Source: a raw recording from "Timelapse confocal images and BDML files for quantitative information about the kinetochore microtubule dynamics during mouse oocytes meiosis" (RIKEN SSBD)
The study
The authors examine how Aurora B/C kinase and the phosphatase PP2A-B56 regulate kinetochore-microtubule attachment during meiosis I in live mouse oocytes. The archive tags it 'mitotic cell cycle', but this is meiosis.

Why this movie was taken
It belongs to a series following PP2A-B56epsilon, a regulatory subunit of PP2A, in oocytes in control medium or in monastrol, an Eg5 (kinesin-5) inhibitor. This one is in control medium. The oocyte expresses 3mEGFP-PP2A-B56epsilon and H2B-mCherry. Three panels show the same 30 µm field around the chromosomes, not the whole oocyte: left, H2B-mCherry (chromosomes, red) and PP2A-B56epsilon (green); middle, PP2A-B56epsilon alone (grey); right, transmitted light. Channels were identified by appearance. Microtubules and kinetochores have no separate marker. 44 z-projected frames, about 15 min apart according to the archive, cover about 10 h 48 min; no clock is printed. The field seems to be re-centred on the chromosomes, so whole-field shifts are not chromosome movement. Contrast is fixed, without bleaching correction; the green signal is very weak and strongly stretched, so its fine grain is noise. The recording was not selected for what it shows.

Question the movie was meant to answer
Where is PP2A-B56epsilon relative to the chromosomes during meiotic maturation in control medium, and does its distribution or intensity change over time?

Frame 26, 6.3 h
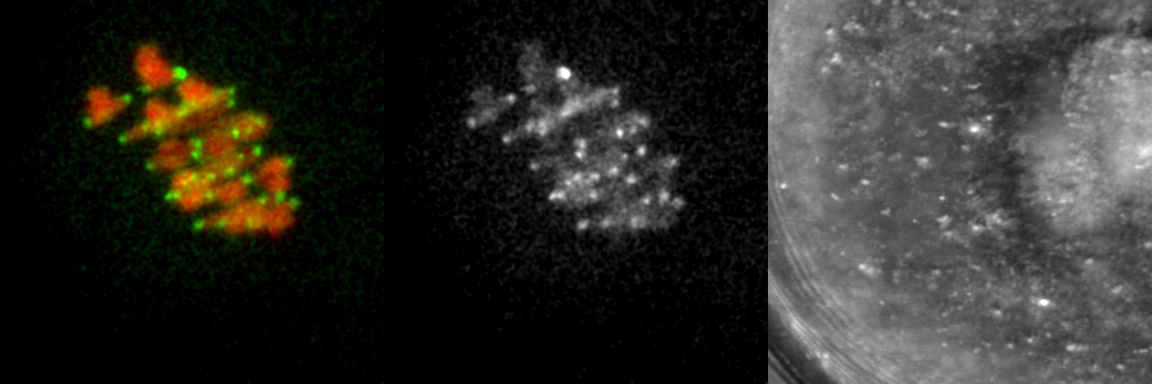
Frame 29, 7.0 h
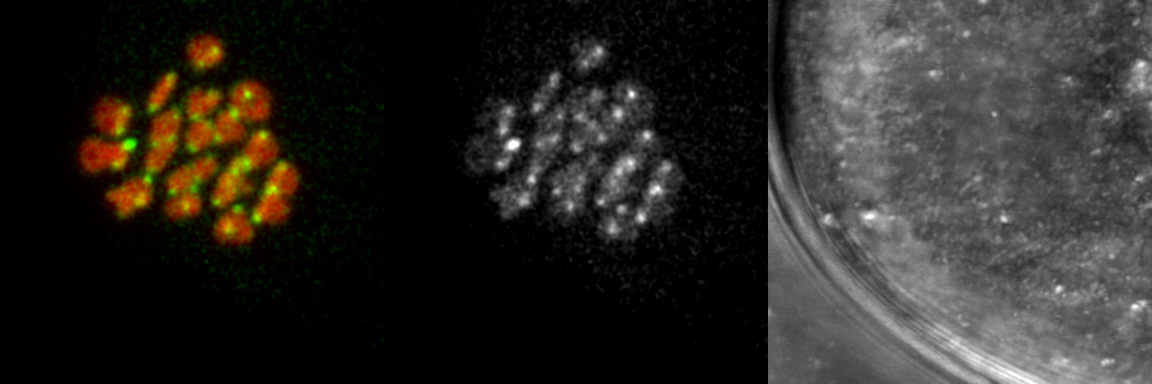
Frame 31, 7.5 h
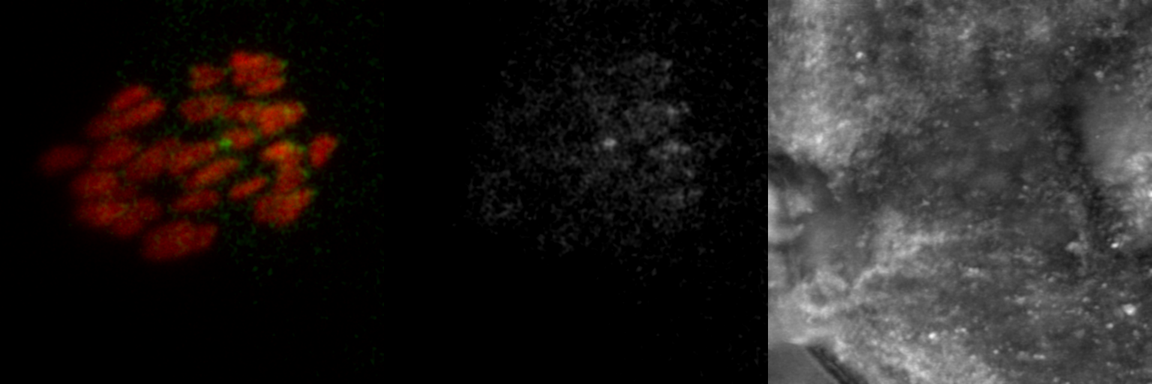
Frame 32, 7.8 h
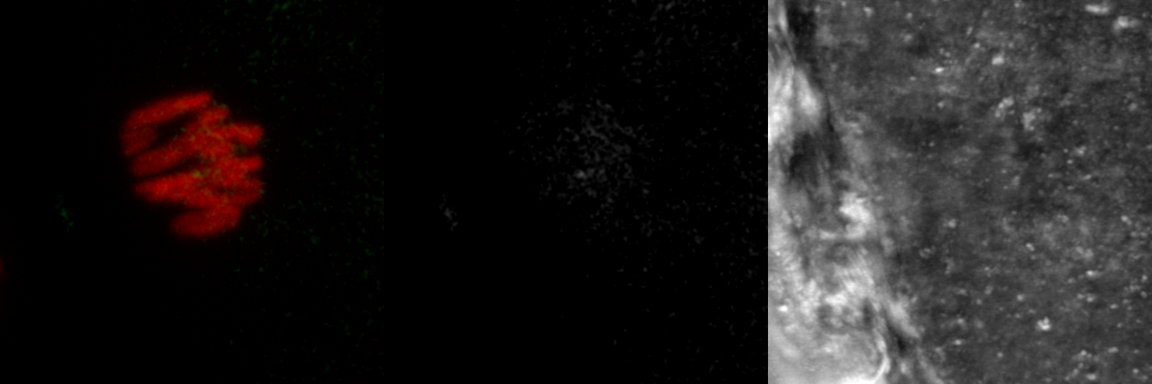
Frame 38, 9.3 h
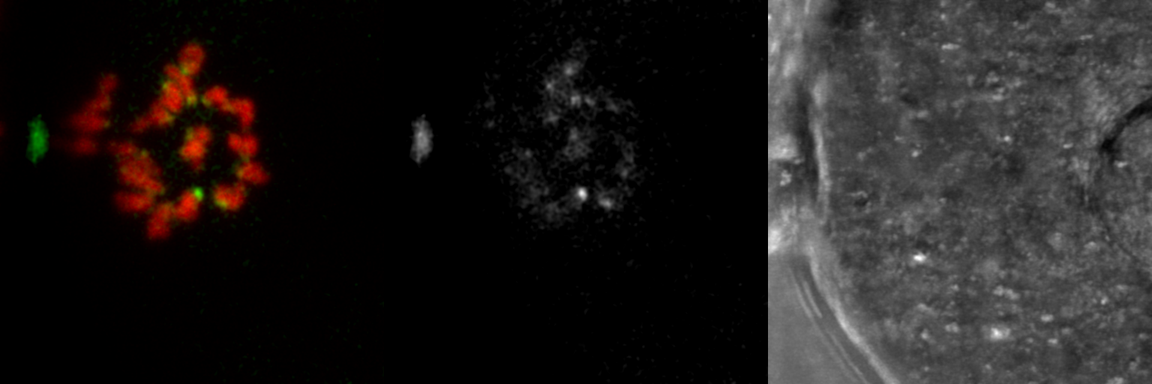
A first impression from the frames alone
PP2A-B56epsilon leaves the chromosomes within about one frame interval at anaphase I and returns without a nucleus re-forming. Seen: paired puncta are strong on almost every bivalent at 7.3 h, mostly gone at 7.5 h, and only a haze at 7.8-8.5 h. First puncta return at 8.8 h and more at 9.0-9.3 h, while H2B-mCherry stays easy to see. Bleaching cannot give a return. Known: sister pericentromeric cohesin must stay protected through anaphase I, and PP2A-B56 with shugoshin is the usual protector. Inference: most of the visible pool is probably released when CDK1 activity falls, so either protection needs only a small residual pool or other B56 isoforms, or it is no longer needed once separase is inhibited again.

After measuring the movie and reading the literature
A phosphatase leaves egg chromosomes during division, then returns
In the one mouse egg cell filmed through the division, a tagged part of the enzyme PP2A-B56 faded from the chromosomes within about 15 to 30 minutes as they first separated, stayed close to the detection limit for about an hour, and then partly came back.

Mouse oocytes run two divisions back to back. Homologues part in meiosis I while sister chromatids must stay joined, and PP2A-B56 is regarded as a guardian of that joint. Here tagged B56epsilon is followed through the division in one oocyte; a second, in monastrol, does not divide. What could not be tested comes first: no replicate of the loss exists, and CDK1, Sgo2, BubR1, Rec8 and the endogenous protein were not imaged. Cause and mechanism are therefore untested.

What is seen is solid for that oocyte. At 7.3 h there are 49 green peaks over chromatin, at 7.5 h 18, at 7.8 h 3. Because half the chromosomes then leave with the polar body, density is the fairer measure: 27 per 10,000 pixels, then 6.8 and 2.3. Summed green over summed red falls from 0.52 to 0.19 to 0.05, stays below 0.08 through 8.8 h, and reaches 0.37 at 10.8 h, a partial return. So departure takes one to two intervals.

Several measurements temper this. A few peaks and a haze over chromatin stay above noise throughout. Clipping hides how much remains. Chromatin green was already declining from 6.5 h. H2B also dims at 7.5-7.8 h. And a simulated clumped, blurred, half-bright frame 30 gives the same low peak count.

Could the processing have made it? The frames are projections with fixed contrast and clipped blacks; a depth change between chromosomes and objective could dim both colours. That may help in two frames, but H2B is back at 8.0-8.3 h while green is not. Clumping cannot lower mean green to 5-10: the simulation gives 30. Clipping exaggerates darkness at the bottom but affects the bright metaphase values little. The monastrol oocyte keeps and increases its signal over the same times, so neither elapsed time nor bleaching explains it.

The best reading is release at meiosis I exit and reloading towards meiosis II. Falling CDK1 activity and loss of receptors are plausible, not shown. The idea that cohesin protection needs only a residual pool, other isoforms, or no protector once separase is inhibited cannot be judged here.

It is not surprising. The nearest paper opened, PMC12436617, states that most Sgo2, the presumed PP2A recruiter, leaves at meiosis I exit in mouse oocytes and returns toward metaphase II. Spermatocytes lose and reload SGOL2 and BubR1, and worm oocytes move B56 to the central spindle in anaphase I. What is left as new is a live time course for B56epsilon in one mouse oocyte, and the probable source paper, not readable here, may already show it. An open question remains: one study finds SGOL2 still maximal by kinetochores in telophase I, which, if right, would part phosphatase from protector.

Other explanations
(1) Bleaching: cannot give a return and is not seen in monastrol; under 2% as sole cause. 
(2) Depth, focus, exposure: contributes in f31-32; about 7% as whole cause, because red recovers in f33-34 without green. Not strictly excluded: green and red may attenuate differently, and no stack exists. 
(3) Clumping of chromosomes: with blur and dimming it reproduces the low peak count but not the low mean or green/red ratio; contributor only, about 3%. 
(4) Transfer to spindle midzone/midbody: compatible; about 35% that a visible share moves. The boundary body fits a midbody, but autofluorescence is not excluded and it drifts at the crop edge. 
(5) Degradation and resynthesis of the tagged protein: untested, about 8%. 
(6) Only the BubR1/kinetochore pool leaves and a dim Sgo2-bound pool stays: about 30%; compatible with the residue.

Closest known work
Nearest: PMC12436617 (opened), mouse oocyte. Its introduction states that most endogenous Sgo2, supposedly required for PP2A recruitment, is displaced from pericentromeric chromatin at meiosis I exit (citing Gryaznova 2021, Mengoli 2021) and recruited again at high levels toward metaphase II. Same cell type and same loss-and-return; differs in being the receptor, not B56epsilon. Left as new: a live time course of the tagged B56epsilon subunit, in one oocyte.
PMC2652116 (opened), mouse spermatocytes: SGOL2, MCAK and BubR1 are lost between late anaphase I and early interkinesis and reload; fixed, male, no PP2A hits in the passages read, and nuclei re-form. 
PMC8629431 (opened), mouse oocyte: SGOL2 maximal beside kinetochores from MI to TI; centromeric REC8 fully gone only after TI. In partial tension with the two above. 
PMC7787666 (opened), C. elegans oocyte: live B56; in anaphase I one subunit is only on the central spindle, the other also on chromosomes; recruiter is BUB-1. 
PMC7072534 (opened): metaphase I accumulation. PMC6398977 (opened): B56alpha/epsilon have the Sgo2-binding motif. PMC12357305 (opened): proposes B56 transfer from BubR1 to KIF4A in anaphase. PMC8013787 (opened): Sgol2 at oocyte metaphase II. PMC8967304 (opened): PP2A-A at MII centromeres. PMC5612927 (opened): Sgo2 in MI. PMC8013791 (id from memory, thought to be Gryaznova 2021): not in the open collection, unchecked.

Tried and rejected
Bleaching as cause (return; monastrol). Depth/exposure as sole cause (frames 33-34). Clumping as sole cause: simulation matches peak count only after added dimming, and misses the mean. Smaller mask after the polar-body set leaves: peak density and green/red ratio still fall. Noise peaks: 0-0.4 expected in frames 30-38 at threshold 20. Complete absence: rejected, residue present. Repeated frames: consecutive frames differ by 7.6-18 units in frames 25-44. Polar-body/oocyte asymmetry in frame 31: measured, not claimed. Midbody quantification: not claimed. A last literature search on B56 at the central spindle was refused because searches were used up.

